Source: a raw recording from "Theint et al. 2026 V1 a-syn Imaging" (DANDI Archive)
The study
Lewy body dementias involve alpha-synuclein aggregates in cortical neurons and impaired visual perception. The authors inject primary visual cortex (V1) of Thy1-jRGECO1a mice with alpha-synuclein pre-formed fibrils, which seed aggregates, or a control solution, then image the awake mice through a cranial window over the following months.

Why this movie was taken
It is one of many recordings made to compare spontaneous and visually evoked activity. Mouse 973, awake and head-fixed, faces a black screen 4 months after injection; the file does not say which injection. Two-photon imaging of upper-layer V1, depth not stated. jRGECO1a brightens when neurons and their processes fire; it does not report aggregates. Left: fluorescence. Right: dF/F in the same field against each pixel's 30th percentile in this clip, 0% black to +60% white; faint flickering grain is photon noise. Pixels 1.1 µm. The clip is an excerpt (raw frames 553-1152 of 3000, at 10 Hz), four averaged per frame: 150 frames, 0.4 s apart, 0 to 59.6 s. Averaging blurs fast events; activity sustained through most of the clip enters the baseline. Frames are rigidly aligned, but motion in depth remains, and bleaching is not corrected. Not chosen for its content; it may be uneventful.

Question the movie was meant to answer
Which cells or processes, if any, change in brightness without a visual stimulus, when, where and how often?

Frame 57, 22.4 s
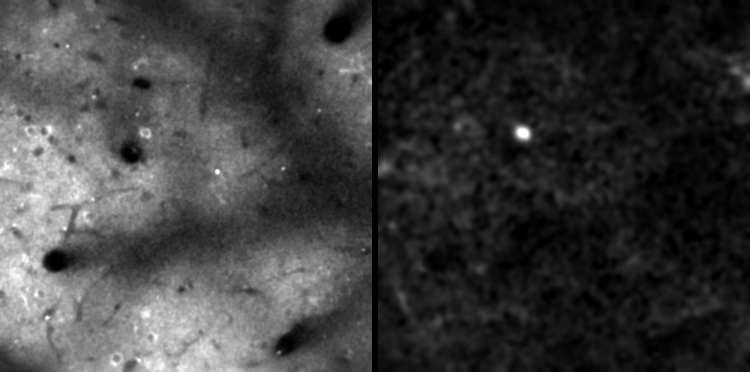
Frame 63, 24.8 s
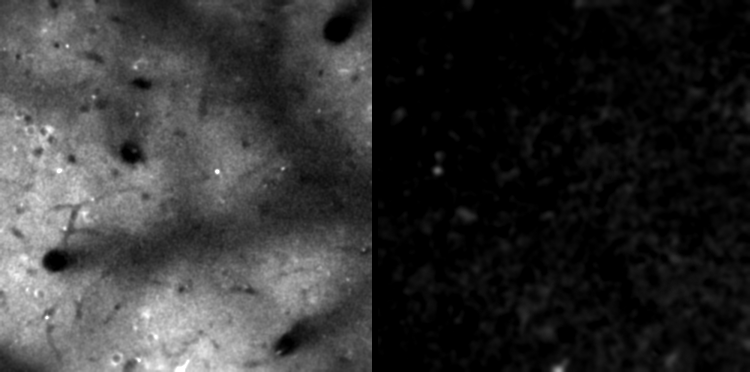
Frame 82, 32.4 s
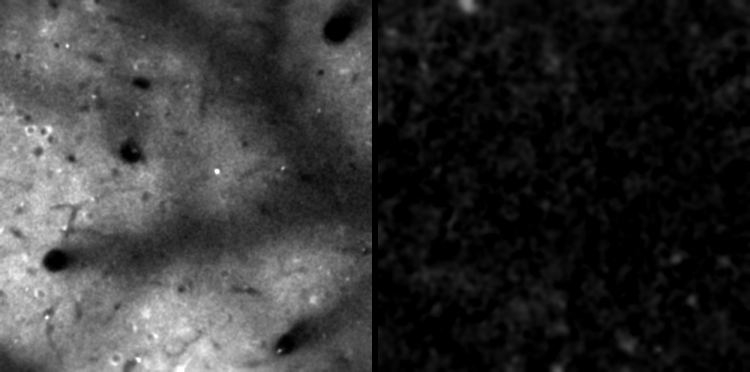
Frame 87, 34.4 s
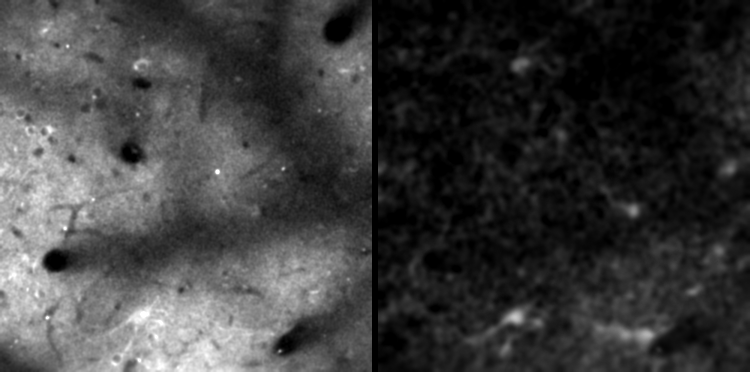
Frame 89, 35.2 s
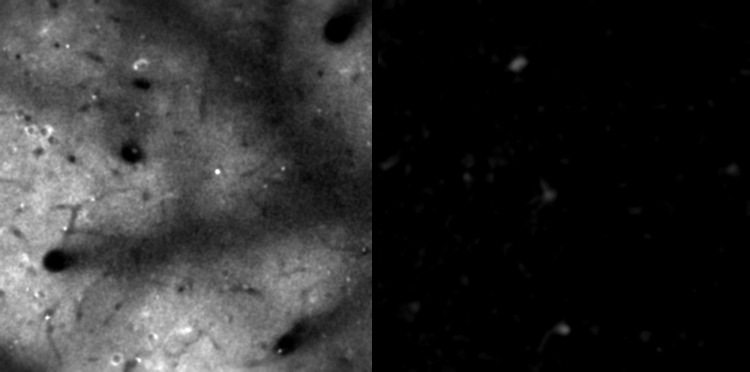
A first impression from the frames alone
One neuron fires in a quasi-regular series about every 4-5 s, with waxing and waning amplitude. The notes place its bouts at 26.0-27.6, 29.2-30.8, 35.2-36.4, 40.0-40.4 and 43.6-44.0 s, so onsets are about 3-6 s apart. The contact sheets also show weak spots at the same place at 16.8, 22.0 and 52.8 s, which the notes do not assign to this cell. Together the events fall near 17, 22, 26-27, 30, 35.6, 40, 44 and 52.8 s, with room for one missed event near 48 s. The large responses are confined to about 26-44 s. Surrounding neuropil is at its floor at 30.4 and 35.2 s, so this is not simply a field-wide input. Slow rhythmic drive, intrinsic bursting with long refractoriness, or a brain-state epoch are guesses; eight events could also look regular by chance.

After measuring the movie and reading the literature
Neuron fires in bouts; no rhythm shown
One nerve cell in the mouse visual cortex lights up about a dozen times in a minute in front of a black screen, but its apparent 4-5 second beat depends on leaving out smaller flashes, and one minute is too short to tell a loose beat from chance.

Not run first: the claim needs the full 3000-frame recording at 10 Hz and behavioural traces. Neither is available here, so a loose rhythm can be neither shown nor excluded.

What is seen is one neuron, a triangular soma with a curved process near the lower edge, that brightens about a dozen times in a minute. Five large bouts peak at 26.4, 30.0, 35.6, 40.4 and 44.0 s, 27-34% above a baseline with about 1.5% noise. The outline repeats, and neither neuropil, field brightness nor other regions follow it. All three weak spots that the reader left unassigned fall on the cell (match 0.87-0.91 against 0.63 for the 99.9th percentile elsewhere). They light mainly the lower-right soma, but so do decaying large bouts; an overlapping second cell remains possible.

Four more events match equally or nearly as well and were not listed: 6.8, 14.4, 41.6 and 42.4 s. Nothing occurs at 48 s, although a marginal brightening follows at 50.0 s. All twelve events give intervals of 0.8-8.8 s and CV 0.62, no more regular than random events (P=0.21). Bout shuffling is borderline or unremarkable, and within 25-45 s the timing is regular only if the five largest bouts alone count (P=0.04; otherwise 0.52-0.94).

Several results speak against my reading. The five largest peaks are evenly spaced (CV 0.22, P 0.012-0.044), and six give P 0.005-0.015 once close peaks are merged. Given free choice of cut, this cell ranks first of 19 in its movie and second of 141 over six movies (P=0.010). Yet random synthetic trains reach that value in 5% of traces, so the best of 19 cells would often do so. The interval test is also weak: it finds about half of synthetic rhythms with 5% jitter and 36% with 25%, so the low count of regular cells, 4 of 141, is weak evidence.

Excerpting and averaging matter. One minute of five holds few events, four-frame averaging merges bursts and sets a dead time that makes events look regular, and contrast clipping flattens large bouts. None of these could create the cell-shaped brightenings; they could help to create the beat.

Irregular bouts, stronger for 18 s, are the best explanation (about 80%); the clustering is post hoc (P=0.028). The nearest opened paper describes irregular, clustered resting firing in awake superficial cortex (PMC4492006), and nothing established here goes beyond it. Cause is untested, the injection is unknown, and the source paper could not be opened.

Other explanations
1. A loose slow rhythm with about 25% jitter, intrinsic or input-driven, about 12%. For: the spacing of the largest 5-6 peaks and rank 2 of 141. Against: extra peaks at 41.6 and 42.4 s, none at 48 s, dependence on cut and merging. Not decidable in one minute.
2. A brain-state or movement epoch at 26-44 s that makes the bouts stronger without a rhythm. A variant of the best explanation, untested: no behaviour data. Against a field-wide version: no correlation with population or field. The clustering is post hoc, P=0.028.
3. Artefact of depth motion, brightness or neuropil, under 2%. Against: same soma and process each time, match 0.95-0.98 near large peaks, neuropil and field do not follow.
4. A second small cell overlapping the soma makes the weak events, about 10% (independent of the rhythm question). For: weak events are confined to the lower-right soma. Against: large bouts decay through the same shape, and two-component NMF found no second source there. If true, it removes the reader's weak events but also 41.6 and 42.4 s, leaving the five large peaks (CV 0.22).
5. Fibril-induced pacing, under 2%: injection unknown and no excess of regular cells in this mouse.

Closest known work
Nearest: PMC4492006 (opened, passages): two-photon imaging of superficial pyramidal neurons in awake rats; resting firing is irregular and clustered in time, with CV of quiet intervals above 1. Same: irregular bouts at rest in superficial cortex. Differs: rat, other sensor, groups of cells, finer intervals, so its CV is not comparable with my 0.62. What is left as new: nothing established, only an unproven loose spacing of 5-6 peaks in one cell.
PMC4908144 (opened, passages): intrinsic slow rhythmic bursting in layer 6b non-pyramidal neurons of juvenile mouse slices. Same: slow bursts of single cortical cells. Differs: deep layer, slice, rhythm demonstrated; the authors suggest that wake-promoting transmitters impede it.
PMC8643497 (opened, passages): awake somatosensory layer 2/3 after striatal fibrils; more spontaneous activity, more synchrony during whisking. Differs: area and injection site; no single-cell rhythm in the passages read.
PMC6181368 (opened, passages): Thy1-jRGECO1a lines, half-decay 110-180 ms; suggests that the bouts here contain several spikes (inference).
PMC8376248 (not opened, search summary): spontaneous ensembles in awake mouse V1.

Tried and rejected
Rhythm tested at several cuts, peak spacings and dead times on two traces; bout shuffling over the clip and within 25-45 s, with synthetic rhythms as positive controls; the reader's freedom of cut applied to 141 regions, with synthetic rhythmic and random trains. Two-source split by NMF: second component was background. Co-firing with other regions and field brightness: none. Re-finding the cell: rec_16236318 aligns at 0.364 but the cell is not recognised; rec_16236331 gives no clear alignment. Clipping: the left panel clips in large bouts, and the right panel also reaches 255 in some. Withdrawn from the first draft: '4 of 141' as strong evidence against rhythms, because the interval test has low power.

